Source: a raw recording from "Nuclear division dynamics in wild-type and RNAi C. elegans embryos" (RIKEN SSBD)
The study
A collection of 3D time-lapse DIC recordings of early C. elegans embryos, either wild type or with one gene silenced by RNAi, made to measure nuclear division dynamics. The record lists three recordings for this gene and four of wild type (N2).

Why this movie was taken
It is one of the three recordings after RNAi of pcf-11 (R144.2); nobody chose it for what it shows, so it may be uneventful. Imaging is label-free DIC: there is no fluorescent marker, and grey levels reflect optical relief and texture. The six panels are six focal planes of the same embryo, 3.5 µm apart, in reading order (top row left to right, then bottom row), so a nucleus can pass from one panel to the next. Scale 0.158 µm per pixel. There are 180 frames, 40 s apart, from 0 to 119.3 min; time since fertilisation is not recorded. Anterior is not marked. Each frame was shrunk and divided by its median brightness, so overall brightness changes are not meaningful. 26 frames are missing and appear black. No wild-type embryo is shown alongside.

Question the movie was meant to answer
When and where do nuclei divide in this pcf-11 RNAi embryo, and does this differ from wild type?

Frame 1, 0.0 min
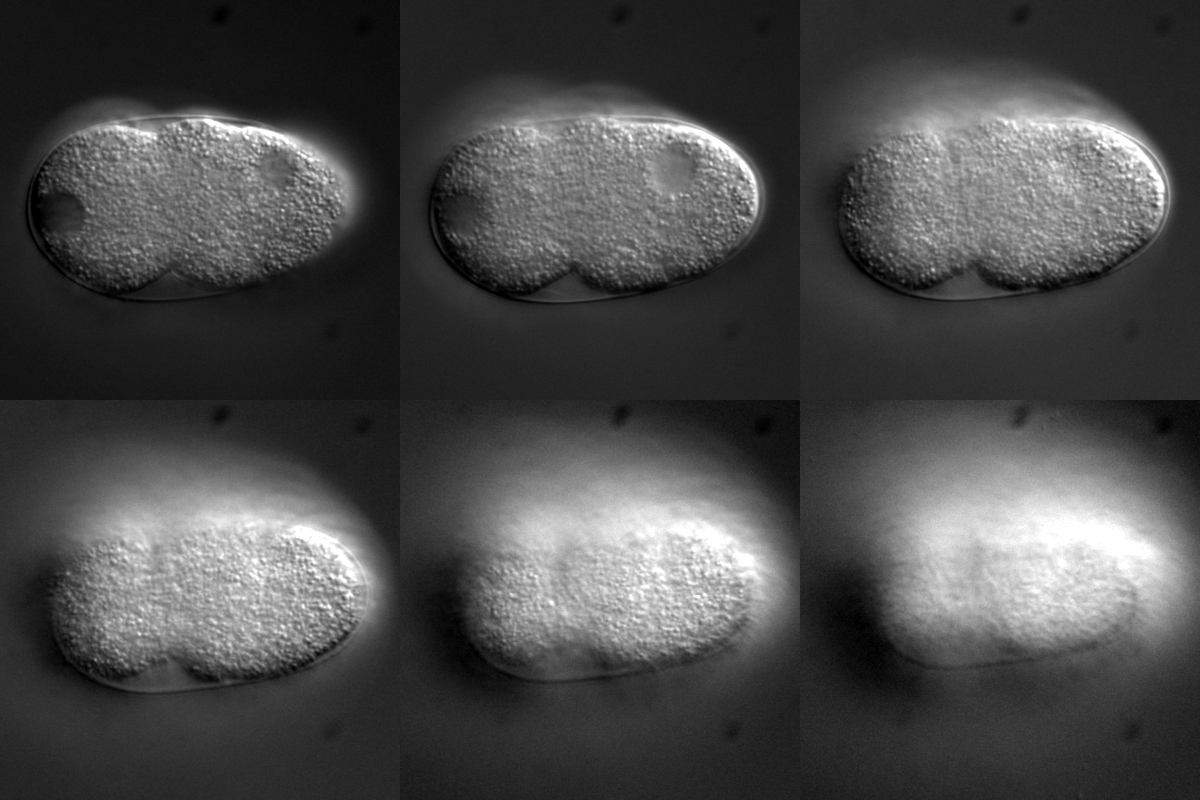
A *C. elegans* embryo fills its eggshell, its cytoplasm packed with yolk granules; nuclei exclude them and appear as smooth discs in DIC. Normally, egg and sperm pronuclei form at opposite ends, meet toward the posterior, and centre with their centrosomes. The spindle then shifts posteriorly, dividing the zygote into a larger anterior AB and a smaller posterior P1, which later divide out of step. PCF-11 is the counterpart of a conserved factor that couples mRNA 3′-end processing to transcription termination. Because the first divisions run mainly on maternal products, RNAi could disturb them by impairing oogenesis, or later by impairing zygotic gene expression; division timing and position will test this.

The embryo is most likely still one cell, at pseudocleavage: two smooth nuclei lie near opposite ends, while actomyosin contraction indents the cortex deeply on one side and only shallowly on the other. Late first cytokinesis is the alternative, but the cytoplasm shows no obvious spindle or asters, and the nuclei lie far from the furrow; a faint line across the furrow in one plane keeps this open. The nucleus pressed against one pole is probably the sperm pronucleus, making that end posterior, to be tested by which pronucleus travels farther. Nothing is yet clearly abnormal.

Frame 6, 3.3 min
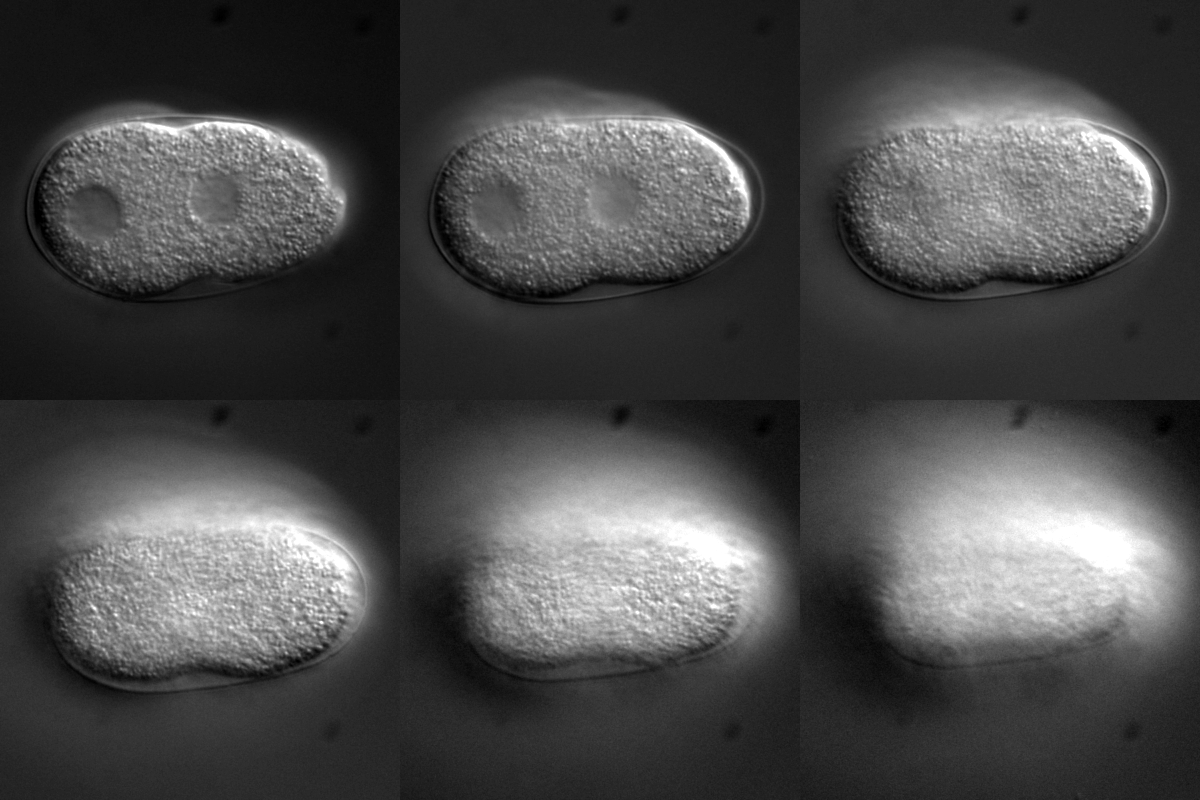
The zygote is bringing its pronuclei together as pseudocleavage relaxes. The furrow first deepens on its shallower side by 1.3 min, then regresses to shallow dents by 3.3 min without separating two cells, so the doubt about late cytokinesis can be dropped. The far pronucleus travels about 9 µm to near mid-embryo, stopping about 6 µm short of where the furrow was deepest, while the one at the pole stays put until after 1.3 min and then moves only about 5 µm inward. That asymmetry supports the traveller being maternal and the pole pronucleus paternal, so the sperm end is posterior.

In wild type, dynein draws the oocyte pronucleus along microtubules of the sperm centrosomes, and their growing asters push the sperm pronucleus off the cortex; the same probably happens here. Both pronuclei look larger, consistent with nuclear import before mitosis. A small knob at the anterior pole may be a polar body. The pronuclei have not met, and polarity and migration look normal so far.

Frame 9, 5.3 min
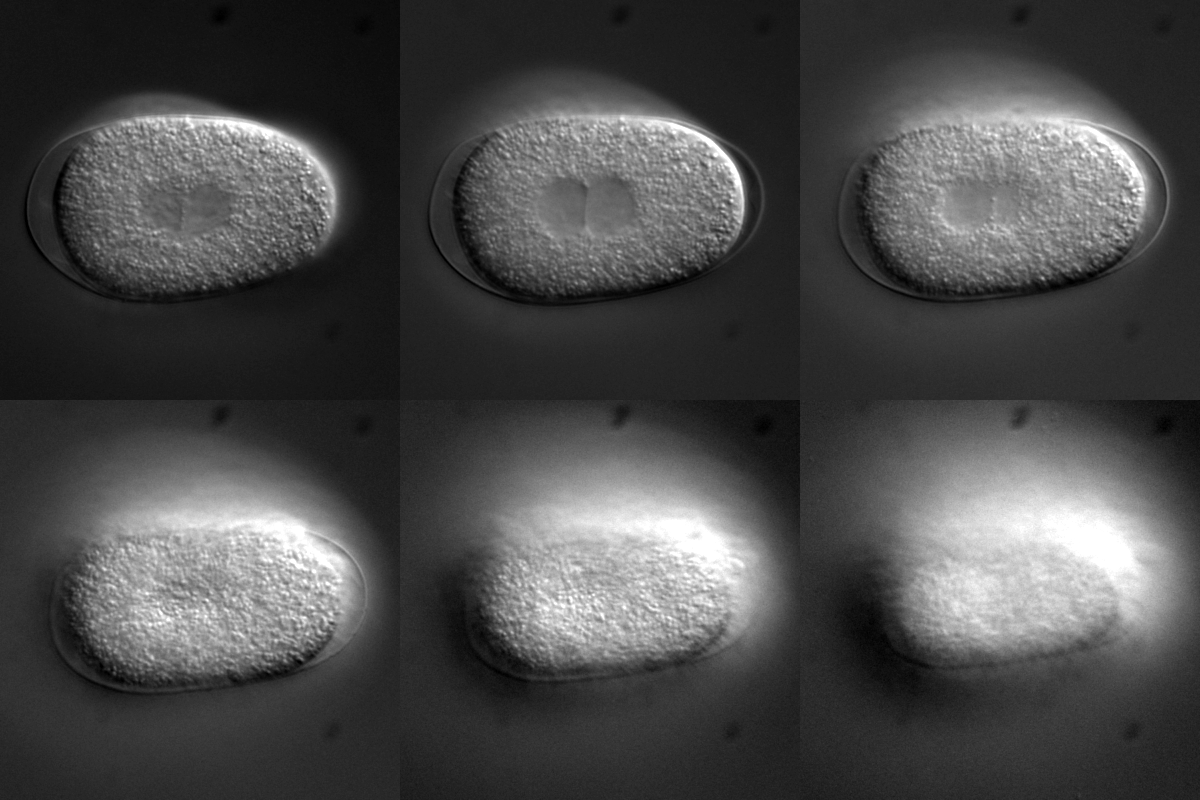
The pronuclei have met in the posterior and are now centring as a pair, so the zygote is preparing for its first mitosis. By 4.0 min the maternal pronucleus has covered another 7 µm or so in 40 s, faster than before, and abuts the paternal one about two-thirds of the way toward the posterior pole. Speeding up near the sperm asters fits dynein pulling. By 5.3 min the joined pair has moved about 6–7 µm anteriorly, almost to mid-embryo, probably as dynein pulls on astral microtubules.

Their straight shared boundary still crosses the long axis. Centrosomes usually flank this junction, so the complex has probably not rotated, although the centrosomes are unresolved. Both envelopes seem intact.

The pseudocleavage dents have gone and the cell has rounded, drawing away from the shell mostly at the posterior, as cortical tension evens out. The anterior knob has vanished, so it was more likely a cortical ruffle than a polar body. Meeting and centring look normal.

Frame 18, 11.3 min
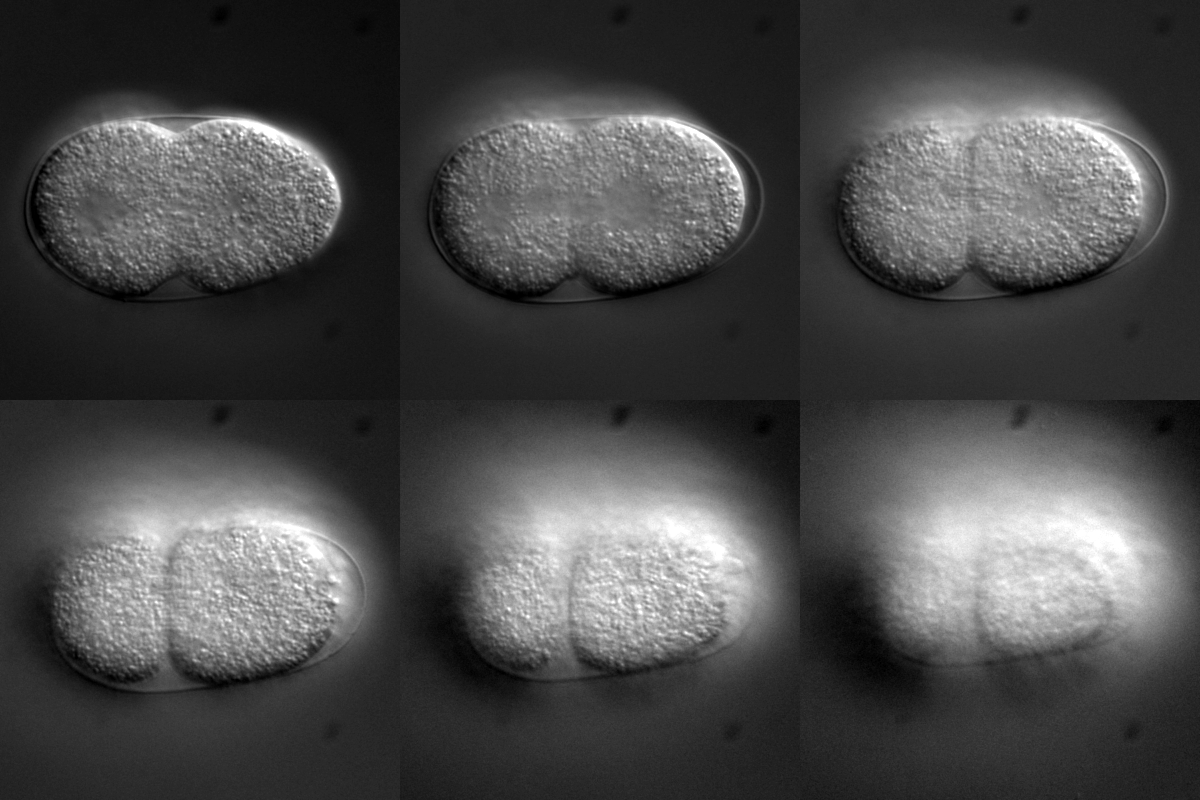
The zygote has gone through its first mitosis and is now in cytokinesis. By 7.3 min the pronuclear pair is losing its smooth outline and transverse boundary, probably as the envelopes break down. By 8.0–9.3 min the clear area lies along the long axis, so centrosome rotation probably finished in between.

The clear area separates into two zones from 10.0 min, marking anaphase asters. By 10.7 min the posterior cell end has pushed out to fill the shell, and a furrow dents one side. Over the next 40 s it cuts right through the deeper planes but stays open in the shallowest. Such one-sided ingression is common in wild type, where RhoA drives actomyosin constriction between the asters.

At 11.3 min the posterior aster sits about 11 µm from its pole, the anterior about 15 µm, consistent with stronger cortical dynein pulling posteriorly. The furrow therefore leaves a larger anterior AB and smaller posterior P1, supporting the earlier axis assignment. Division position looks normal, arguing against a gross polarity or spindle defect.

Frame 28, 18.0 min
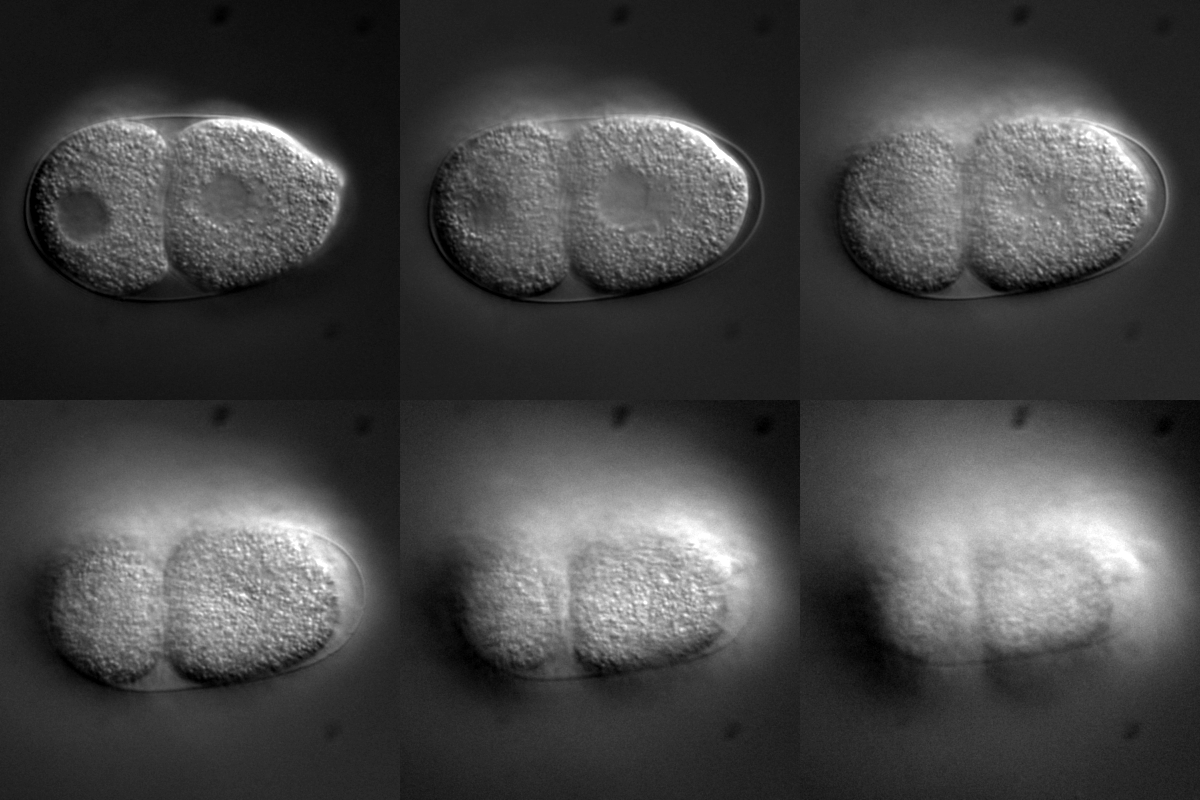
The embryo has completed cytokinesis and both daughters are passing through the short interphase of the two-cell stage. By 12.7 min the furrow crosses the shallowest plane too, fully separating AB and P1; a clear band still spans the boundary at 13.3 min, probably central-spindle remnants.

Smooth nuclei become recognisable by 14.7 min as envelopes re-form, then swell, presumably through nuclear import and, in these rapid cycles, DNA replication. By 18.0 min AB's nucleus is about 9 µm across and P1's about 8 µm, fitting AB's larger cytoplasm and usual lead in the cycle. P1's nucleus has also shifted roughly 3 µm posteriorly, probably carried by its centrosomes and cortical pulling. Neither cell has visibly divided; the faint transverse line in AB's nuclear region does not establish a spindle.

AB's anterior tip is drawn into a point, from cortical contraction or a tether to the shell or a polar body. Exit from mitosis looks normal; the AB–P1 division delay is the next test.

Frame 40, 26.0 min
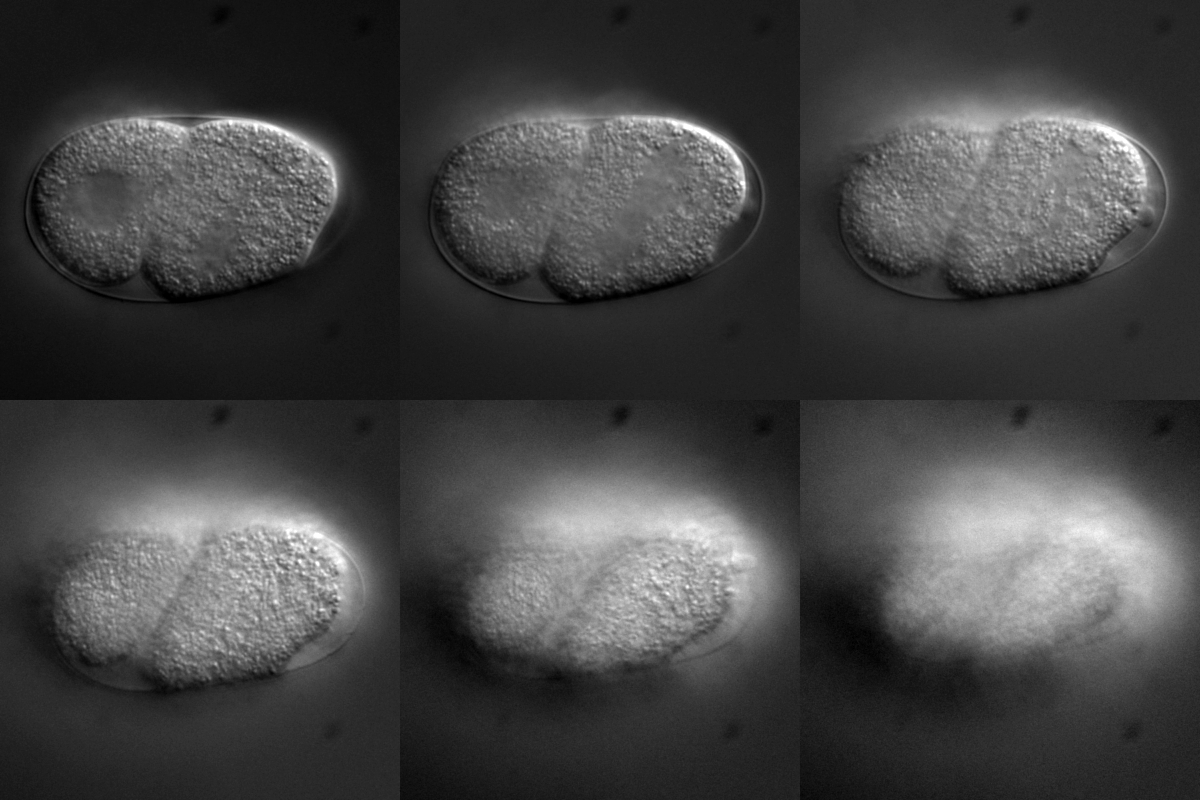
AB has entered mitosis ahead of P1 and by 26.0 min is probably in anaphase. First it rounds up, losing its anterior point by 19.3 min and bulging into P1 by 20.7 min, as expected from rising cortical tension. Its nucleus stays smooth until about 22.0 min, then becomes irregular by 23.3–24.7 min, suggesting envelope breakdown.

By 26.0 min an oblique clear zone replaces the nucleus, and AB stretches the same way, probably as its spindle elongates. In wild type, AB's transverse spindle skews when the eggshell blocks its elongation. The tilted AB–P1 boundary and the space opening at the anterior fit this. The posterior-leaning end would become ABp, marking the future dorsal side. No furrow has yet separated the daughters.

P1's nucleus has enlarged slightly and moved about 5 µm toward the cell centre; its edge is now fuzzy, perhaps nearing breakdown. The AB-first order looks normal; P1's anaphase will give the delay.

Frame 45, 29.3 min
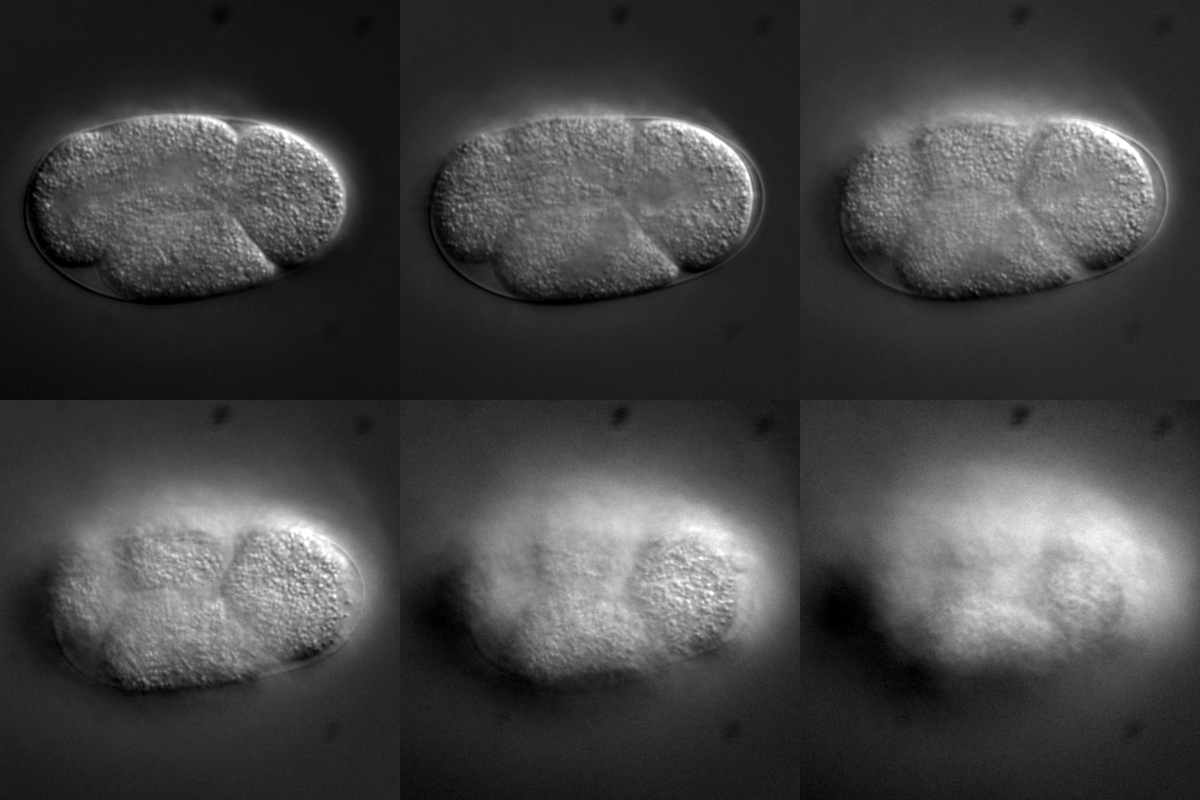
AB has divided into ABa and ABp, and P1 has followed into cytokinesis, so the embryo is reaching four cells. AB's furrow dents its anterior-facing side at 26.7 min, probably by RhoA-driven actomyosin constriction, and separates the daughters in most planes by 28.0–28.7 min. ABa refills the anterior gap, while ABp slides about 5–6 µm posteriorly over P1, skewing their boundary further. This supports calling ABp's side dorsal. A small smooth disc in ABa at 28.7–29.3 min suggests that its nuclear envelope is re-forming.

P1's nucleus loses its outline by about 27.3 min, and its clear zone stretches along the long axis by 28.0 min, as expected when P1's spindle rotates. At 29.3 min a furrow appears in the middle planes but not clearly in the first, probably because ingression is incomplete. It marks off a small posterior P2 from a larger EMS.

The furrows appear about 2.7 ± 0.7 min apart, close to the roughly two-minute wild-type lag at typical temperatures, so timing and position look normal.

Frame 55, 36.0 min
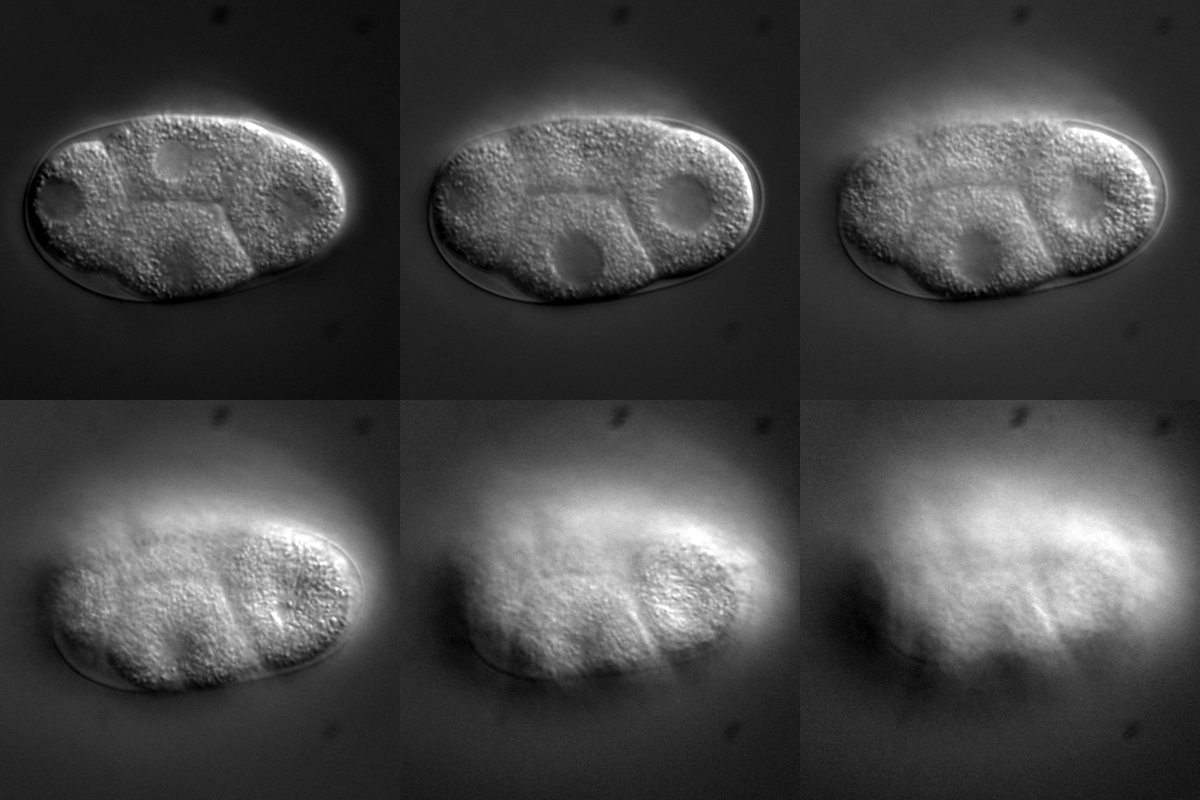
The embryo has completed its second round of divisions and is now in four-cell interphase, preparing its nuclei for the next mitoses. By 31.3 min a boundary closes between P2 and EMS in the shallowest plane, completing P1's cytokinesis. P2 stays rounded, with an open cleft beside EMS, until 34.7 min, then flattens against it by 36.0 min, as expected when mitotic cortical tension falls and adhesion spreads the contact. ABp likewise changes from bulging into EMS to a straighter contact.

Each cell has one smooth nucleus that swells, probably by import during DNA replication. ABa's and ABp's reach about 8–9 µm, against about 6–7 µm in EMS and P2, consistent with AB's head start. ABp's nucleus moves about 4 µm dorsally and P2's about 3 µm posteriorly, probably carried by centrosomes.

In wild type, P2 uses these contacts to signal to ABp (Notch) and EMS (Wnt), and somatic zygotic transcription begins around now; DIC reveals neither. Arrangement looks normal. Next comes whether ABa and ABp divide together, before EMS and P2.

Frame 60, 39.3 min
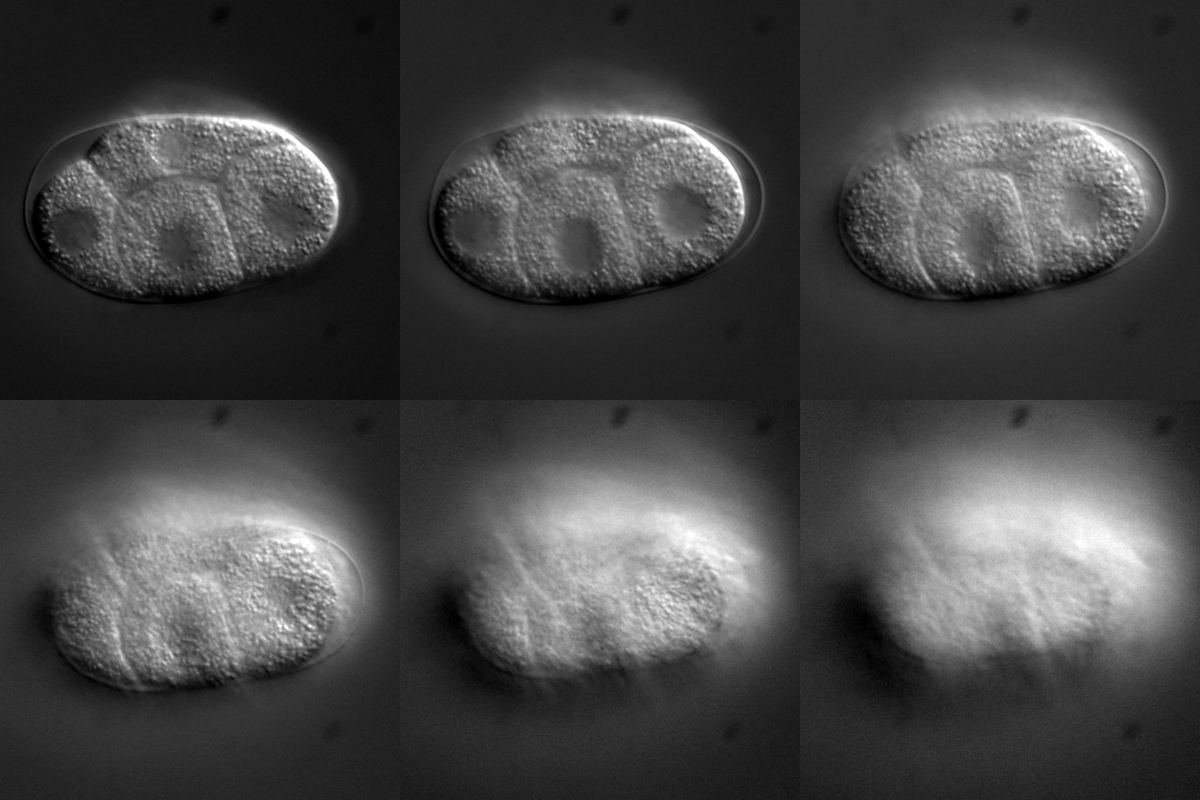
ABa and ABp are rounding up toward mitosis ahead of EMS and P2, as expected from rising cortical tension. ABp's dorsal-posterior edge draws in and its ventral side domes further into EMS, while ABa's contact with EMS curves outward and ABa pulls about 1–2 µm from the anterior shell. ABp's nucleus, round at 36.0 min, narrows along the long axis by 38.7–39.3 min and its edge blurs, suggesting envelope breakdown is near or under way. ABa's is also fuzzier but still roundish. Neither cell shows anaphase or a furrow. In wild type their spindles form roughly left–right, here through the focal planes, so they would be hard to see.

P2 slides dorsally as ABp yields space, its nucleus moving about 4 µm the same way, and a gap opens ventrally where EMS and P2 separate at the shell from 38.0 min. This is probably passive repacking, though EMS contraction could contribute. P2's nucleus stays smooth. The AB-first order still looks normal.

